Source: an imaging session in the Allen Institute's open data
# The neuron that dropped out of its group

In this session one neuron in a mouse's motor cortex was given control of a water spout. It looked like a good choice. In the minutes before the task it was among the most active cells recorded, firing in large bursts together with three partners. Had it stayed as active and as bright, it would have won virtually every trial.

It did not. Its partners kept bursting, about once per trial and especially after a reward, but while the spout approached the chosen neuron barely joined them. The spout crept forward mostly on that cell's background glow, and the mouse never improved. About half of the recorded cells were nevertheless closely organised around the task. They became active in two steps as the spout approached, reflected whether the last trial had paid, and fell almost silent when the mouse licked.

## The circuit and the task

Layer 2/3 of motor cortex is a recurrent network that combines sensory and other long-range input and excites the deeper neurons that send commands to the body. A brain-computer interface tests how flexible this network is by making reward depend on a single cell, the conditioned neuron. In a published version of this task, mice raised that neuron's activity within tens of trials while most other cells changed little (Daie and colleagues, 2026, bioRxiv preprint).

Here, 21 hand-picked cells were imaged with a two-photon microscope, 150 µm deep in the primary motor cortex of a head-fixed, water-restricted male mouse about 15 weeks old. The records give neither the cell type nor the day of training. The mouse carried the gene-editing enzyme Cas9, but no edit is documented. Imaging covered 1.7 minutes without a task, then 135 trials in 28 minutes.

Each trial began with a tone. The brighter the conditioned neuron was above a threshold, the faster the spout advanced. If it covered 7 mm within 10 seconds, the trial was a hit and a lick released water. Either way, the spout stayed put for about three seconds and then withdrew. After a hit, the next trial also waited for the neuron to be briefly quiet. Licks registered only on contact, and on 81% of rewarded trials the tongue met the spout just before it arrived.

Activity is given as the percentage rise in fluorescence above a cell's baseline. A "transient" is a brief rise to at least 50%, taken as a sign of a cluster of spikes.

## 1. The conditioned neuron fell out of most of its ensemble's bursts

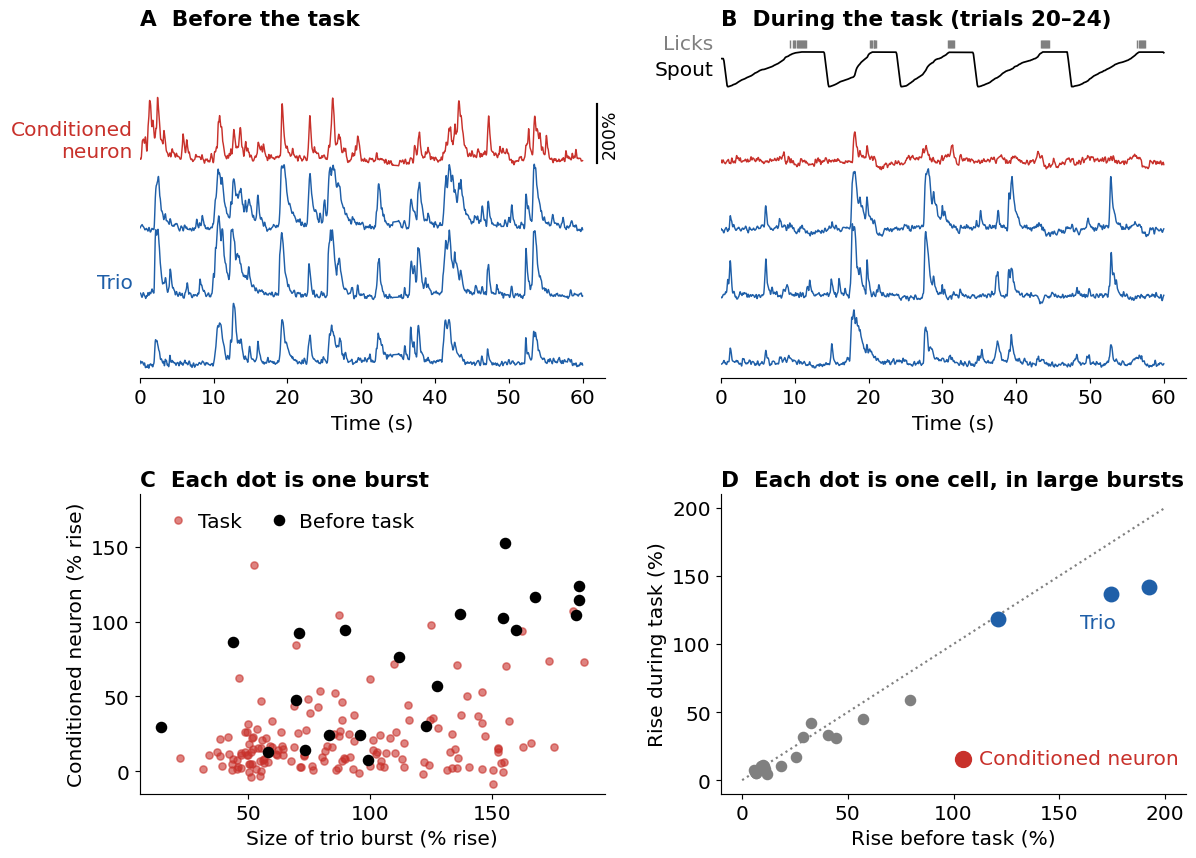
Three cells, here called the trio, fired almost as one. Their pairwise correlations during the task were 0.80 to 0.83. Their frame-to-frame noise was nearly independent and their rise times differed consistently, so they are not one signal counted three times, though separate branches of one neuron cannot be excluded. The trio produced 12 joint bursts per minute before the task and 5.7 per minute during it, 159 in all.

Before the task, the conditioned neuron was effectively a fourth member. In large bursts, those in which the trio more than doubled its brightness, the conditioned neuron rose by a median of 105% (11 bursts). In large bursts during the task it rose by 16% (59 bursts), while the trio's own rise slipped only from 155% to 134%. No other cell lost nearly so much of its burst response. The conditioned neuron's correlation with the trio halved, from 0.69 to 0.35. Its transients fell from 18 to 3.7 per minute, although nearly all active cells slowed, typically by half, and two almost as much.

The loss depended on when the burst came. In the dozen or so large bursts at the start of a trial, the conditioned neuron still rose by a median of about 70%. It was the far commoner bursts during the spout's approach, equally large in the trio, that left it behind.

The cell had not died or drifted out of view, although a small shift in focus may have contributed. It still produced occasional transients of up to 180%, against 220% beforehand. Nor can conditioning be blamed with any confidence, because the decline may have begun before the task. Its response was about 0.7 of the trio's in the first two thirds of the pre-task period and 0.3 in the last third, which held only a handful of bursts. The weakening continued into the task, with a correlation of 0.55 over the first 25 trials and 0.30 thereafter.

A plausible mechanism is that this neuron receives the same input as the trio but sits further from firing threshold. It would then join in only when something else lifts it, such as the arousal of a newly head-fixed animal or the start of a trial. That is a guess, since arousal was not measured. What the session does show is that a cell's part in an ensemble can change with time and circumstance while the core of the ensemble stays intact.

## 2. Background glow moved the spout, and performance never improved

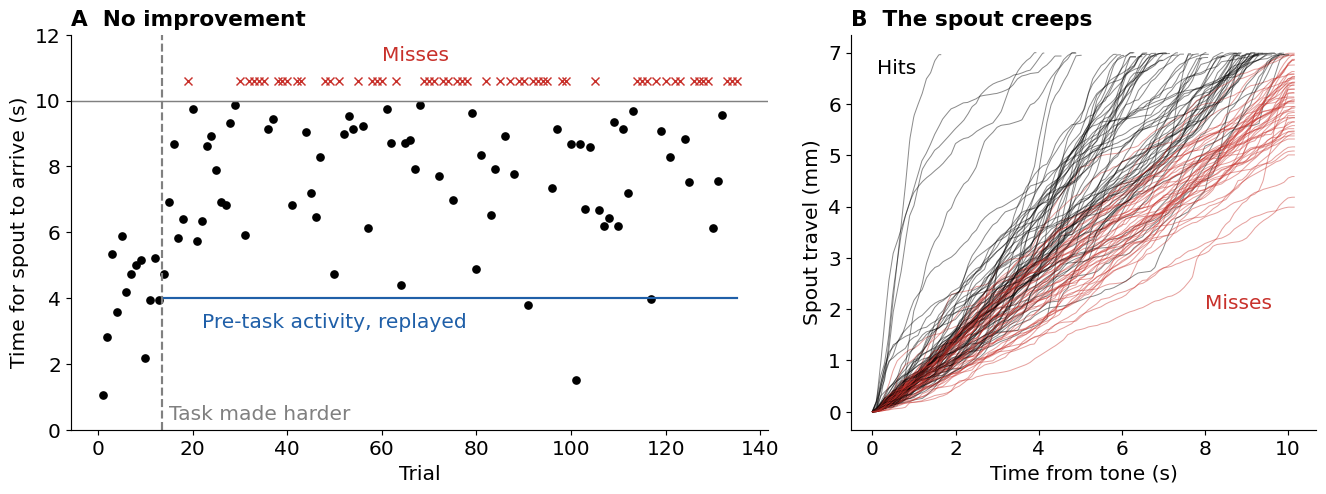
The mouse hit on all of the first 13 trials, in a median of 4.2 seconds. The spout's speed for a given brightness was then cut by 35%. From there on, the mouse hit on 69 of 122 trials (57%), in a median of 7.9 seconds. It scored 61% in the first half of those trials and 52% in the second. The conditioned neuron's activity showed no trend across them (rank correlation −0.02).

The neuron's earlier signal would have done far better. Fed through the harder rule, its pre-task activity delivers the spout in time from virtually every starting point, in a median of 4.0 seconds. Part of that advantage was simply brightness. Scaled down to the cell's dimmer baseline during the task, the same activity succeeds 76% of the time.

The spout moved at all largely because the threshold lay below the cell's resting brightness, a glow that probably includes surrounding tissue and spikes too sparse to resolve. The signal exceeded the threshold 79% of the time. The quiet stretches between transients would on their own have delivered the spout in 10 to 12 seconds, just outside the deadline. Transients supplied only 13% of the drive, or 36% if rises half as large are counted too. The final second of a hit carried a median 17% of the travel, whereas in the published task most of the travel came in that second.

Success therefore hung on very small changes. Four misses in five ended within 1.5 mm of the goal. The mouse still hit on 15 of the first 16 harder trials, and misses became common only as the cell's baseline dimmed, by about 5% over the task. Undoing that dimming in a replay lifts the hit rate to 91%.

This may help explain the lack of improvement. To strengthen the right activity, the brain needs reward to follow that activity more reliably than it follows anything else. Here a nearly silent neuron produced much the same slow approach as a modestly active one, and water came more than half the time as things stood.

## 3. Bursts unfolded in two steps

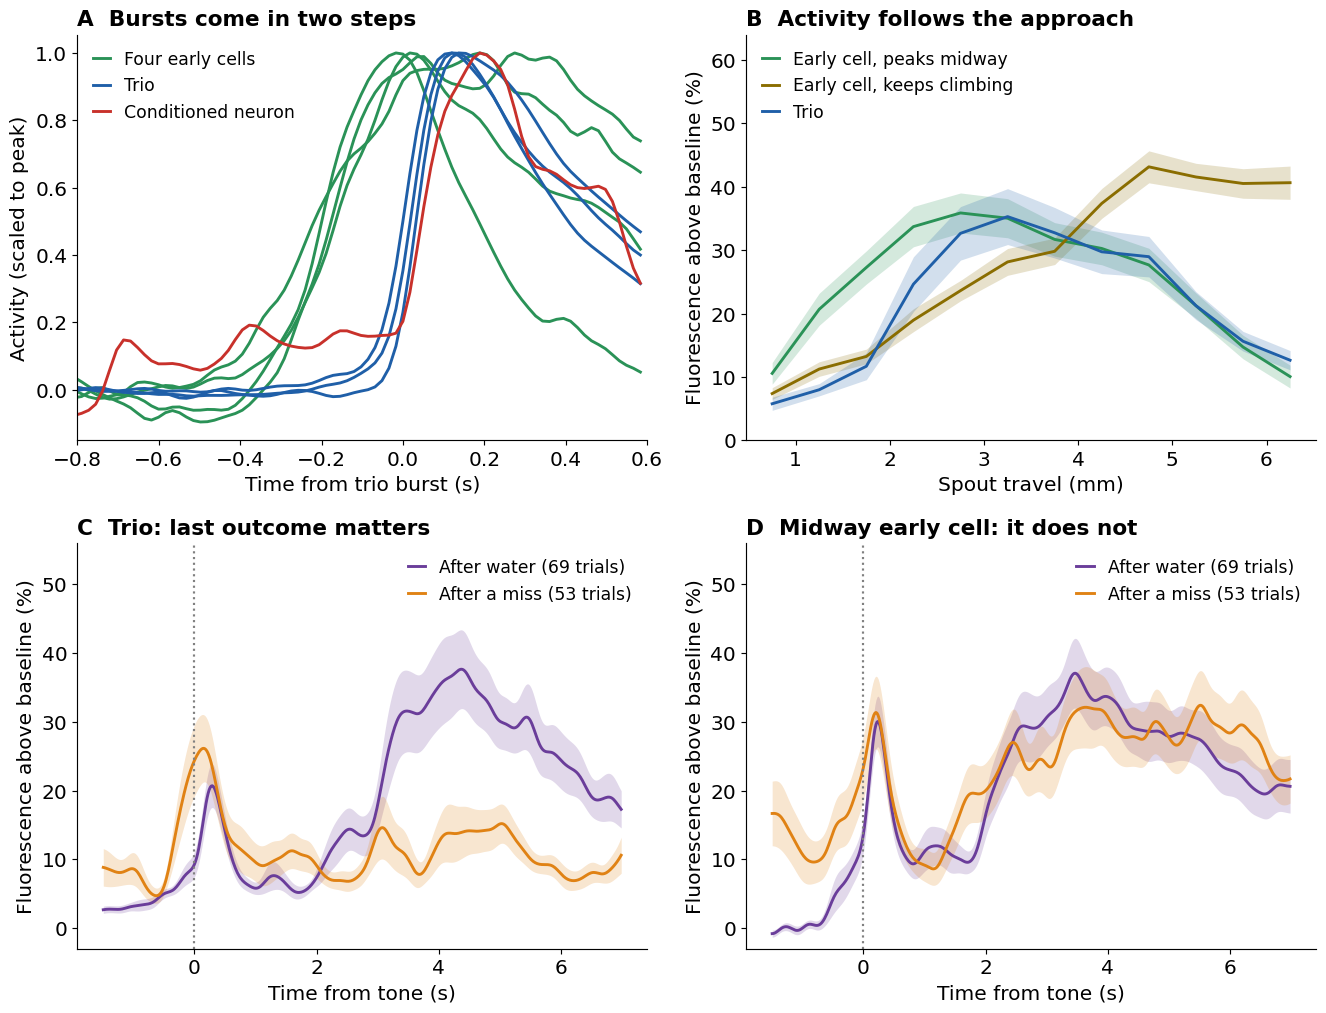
The trio was usually not the first to fire. Four other cells, the early cells, reached half their peak about 0.2 seconds ahead of it on average (panel A), and they led in about four bursts out of five. The three trio cells then rose within about 30 milliseconds of one another. The conditioned neuron, to the extent that it responded, rose with this second step. With two weaker participants, these make up ten burst cells, about half of the sample.

The first step often occurred without the second. Of 360 joint events in the three strongest early cells, 27% were followed by a trio burst within 0.6 seconds, against 7% expected by chance.

The delay was not fixed. It was about 0.2 seconds while the spout approached and about 0.1 seconds at the start of a trial. It looked shorter still before the task, though those bursts were too few to be sure. Differences in how quickly each cell's fluorescence responds are therefore unlikely to be the whole explanation. Brain movement, sampled about once a second, averaged less than 1 µm during bursts.

A fifth of a second is far too long for a single synapse. The two groups may instead belong to successive phases of one action, such as preparing and then making a paw movement or a shift of posture. Uninstructed movements are known to shape activity widely in the mouse brain, particularly in motor regions (Wang and colleagues, 2025, Nature Neuroscience). No body movement other than licking was measured here, so any such action remains unidentified.

## 4. The other burst cells became active as the spout approached

Trial onset, meaning the spout's withdrawal followed about 0.7 seconds later by the tone, briefly excited 11 of the 21 cells, including the conditioned neuron. One early cell responded within a tenth of a second of the tone. A lull followed, and then a second, longer wave as the spout came closer. Nine of the ten burst cells took part in this wave, gaining 5 to 19 percentage points. The exception was the conditioned neuron, which gained one point, no more than chance.

The trio burst during the approach on 93 of 135 trials. Its first burst came at a median of 3.8 seconds, with the spout 2.7 mm along. Bursts ran at 11 per minute between two and six seconds after the tone, and at about 4 per minute just before and after that window.

Different cells favoured different parts of the journey (panel B). The trio and one early cell peaked near 3 mm and subsided as the spout came within reach. Another early cell climbed until about 5 mm and stayed high until licking began.

For these two early cells, spout position predicted activity on held-out trials better than elapsed time did. It explained 5% of the variance against 2% in the first cell, and 15% against 11% in the second. The advantage was clear in six of twelve cells examined. However, the spout's position itself depends on the conditioned neuron's recent activity. When the position one second earlier was used to weaken that link, the advantage stayed clear in only two cells. For the trio, position and time could not be told apart.

One guess is that the mouse sensed the spout coming, perhaps with its whiskers, and that these cells reflect its preparation to drink. For most of them, an expectation that builds with time since the tone would fit about as well.

## 5. A reward doubled the chance of the next mid-trial burst

The trio's mid-trial burst depended strongly on the previous trial (panel C). Under the harder rule, it appeared two to six seconds after the tone on 53 of 69 trials that followed water (77%). It appeared on only 20 of 53 trials that followed no water (38%). The trio's mean activity in that window was 26% above baseline in the first case and 11% in the second. Its brief response at trial onset got no such boost, and was if anything larger after a miss.

Water mattered more than licking. After a trial on which the mouse licked but got nothing, the burst appeared 42% of the time, close to the 33% after a trial with no licks. Slow changes in motivation do not account for the effect, which held when trials were compared only with their near neighbours (p < 0.001). Nor was the trio merely better rested after a reward. Among trials with no burst in the preceding six seconds, the figures were 83% and 38%. The effect lasted one trial, and the outcome two trials back added nothing detectable.

The early cells were less affected. The three strongest averaged 29% after water and 22% otherwise. Two of them accounted for that gap, and the one that peaked midway showed no difference during the approach (panel D). Their joint events were followed by a trio burst 45% of the time after water and 27% of the time otherwise. Reward thus seems to have favoured the passage from the first step to the second, some seven or eight seconds after the water was delivered.

The trio was not simply repeating what had just paid. After water, the burst was as likely when the rewarded trial had lacked a mid-trial burst (18 of 22 trials) as when it had contained one (36 of 47). A general after-effect of reward fits better, perhaps lingering neuromodulation or a more eager mouse.

The extra bursts bought little, because they hardly recruited the one cell that counted. Trials with a burst were more often hits (66% against 43%), but that gap was not reliable once slow swings in performance were allowed for. A reward did not reliably improve the next trial's outcome either.

## 6. The burst cells fell silent during licking, with or without water

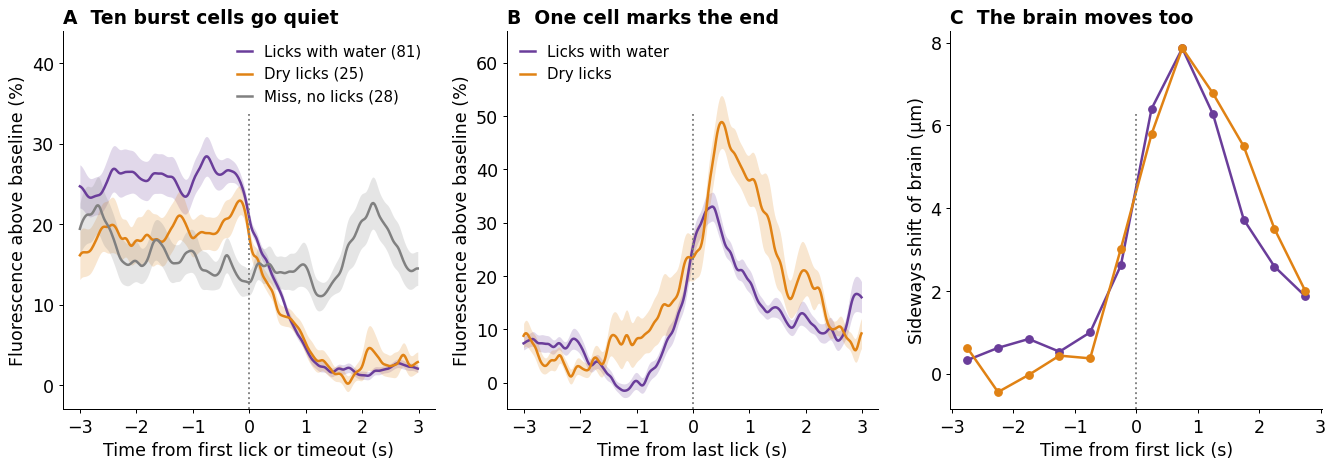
Lick bouts lasted about a second. Across 106 bouts, transients in the ten burst cells fell from 14.4 per cell per minute just before licking to 1.3 in the period from 0.5 to 2.5 seconds after the first lick, a drop of about 90%.

Near misses supplied a natural control, because the mouse often licked a spout that had stopped just short and stayed dry. In 25 dry bouts, transients fell from 10.9 to 2.3 per minute, and mean fluorescence reached the same floor as after water. On 28 misses without licks, where the spout typically stopped almost a millimetre further away, the rate was 9.2 per minute both before and after it stopped. The silence therefore went with licking a nearby spout. It did not need water, and the end of a trial was not enough to produce it.

Licking also shifted the brain by about 7 µm within the imaging plane (panel C), which is enough to distort these signals. Four almost inactive cells dimmed by about 4 percentage points, and other quiet cells changed by up to 10 in either direction, so small changes cannot be trusted. But the burst cells lost 22 points, and their discrete transients all but disappeared. They were still quiet one to two seconds after the last rewarded lick, when the shift had fallen to about 2 µm. Most of the effect is probably neural.

These cells seem to serve something the mouse does while waiting and stops doing in order to drink. Their excitatory input may simply be withdrawn, or circuits for licking may inhibit them, and fluorescence cannot distinguish the two. The conditioned neuron's drive on the spout also fell by about two thirds after licking began, perhaps partly through brain movement. Licking was not the main cause of failure, however, since it began before the deadline on only 11 of the 53 misses.

## 7. One cell marked the end of licking, most strongly when no water came

One cell ran against the rest. It was quiet as licking began, rose as the bout ended and peaked 0.3 to 0.5 seconds after the last lick (panel B of the figure above). It rose after 90% of bouts, and its transients increased from about 2 to 16 per minute. It did not respond when a trial timed out without licking.

After dry licks it peaked about half as high again as after water and stayed up longer. Averaged over the 1.5 seconds after the last lick, its response was twice as large, at 31 against 16 percentage points (p = 0.0002). The difference survived allowance for bout length, time in the session and the dimming of other cells. The brain's peak shift was also much the same in the two kinds of bout. A second cell brightened after both kinds, but by only about 9 points and with few transients, which movement could explain.

The first cell could be signalling an attempt that went unrewarded, though that cannot be its only role, since it also produced about 12 transients per minute before the task. It could equally follow a mouth or paw movement that ends a bout and is more vigorous when there is nothing to swallow. In either case, activity in this patch of cortex differed between success and failure twice: at once in this cell, and several seconds later in the trio.

## What this session adds

These are 21 selected cells in one mouse, and their signals include some light from surrounding tissue. The fractions should not be read as a census of motor cortex, and the order in which cells fired does not prove that they are connected.

Within those limits, the session separates two things that are easily confused: a circuit being engaged by a task, and a circuit controlling it. The network had a well-timed burst that reward made more likely, and minutes earlier the conditioned neuron had been bursting with the same cells. In a replay, restoring that link lifts the hit rate from 57% to about 80%, a real gain but a smaller one than undoing the cell's slight dimming. Over 81 rewards the link was not restored, perhaps because water came often enough without it.

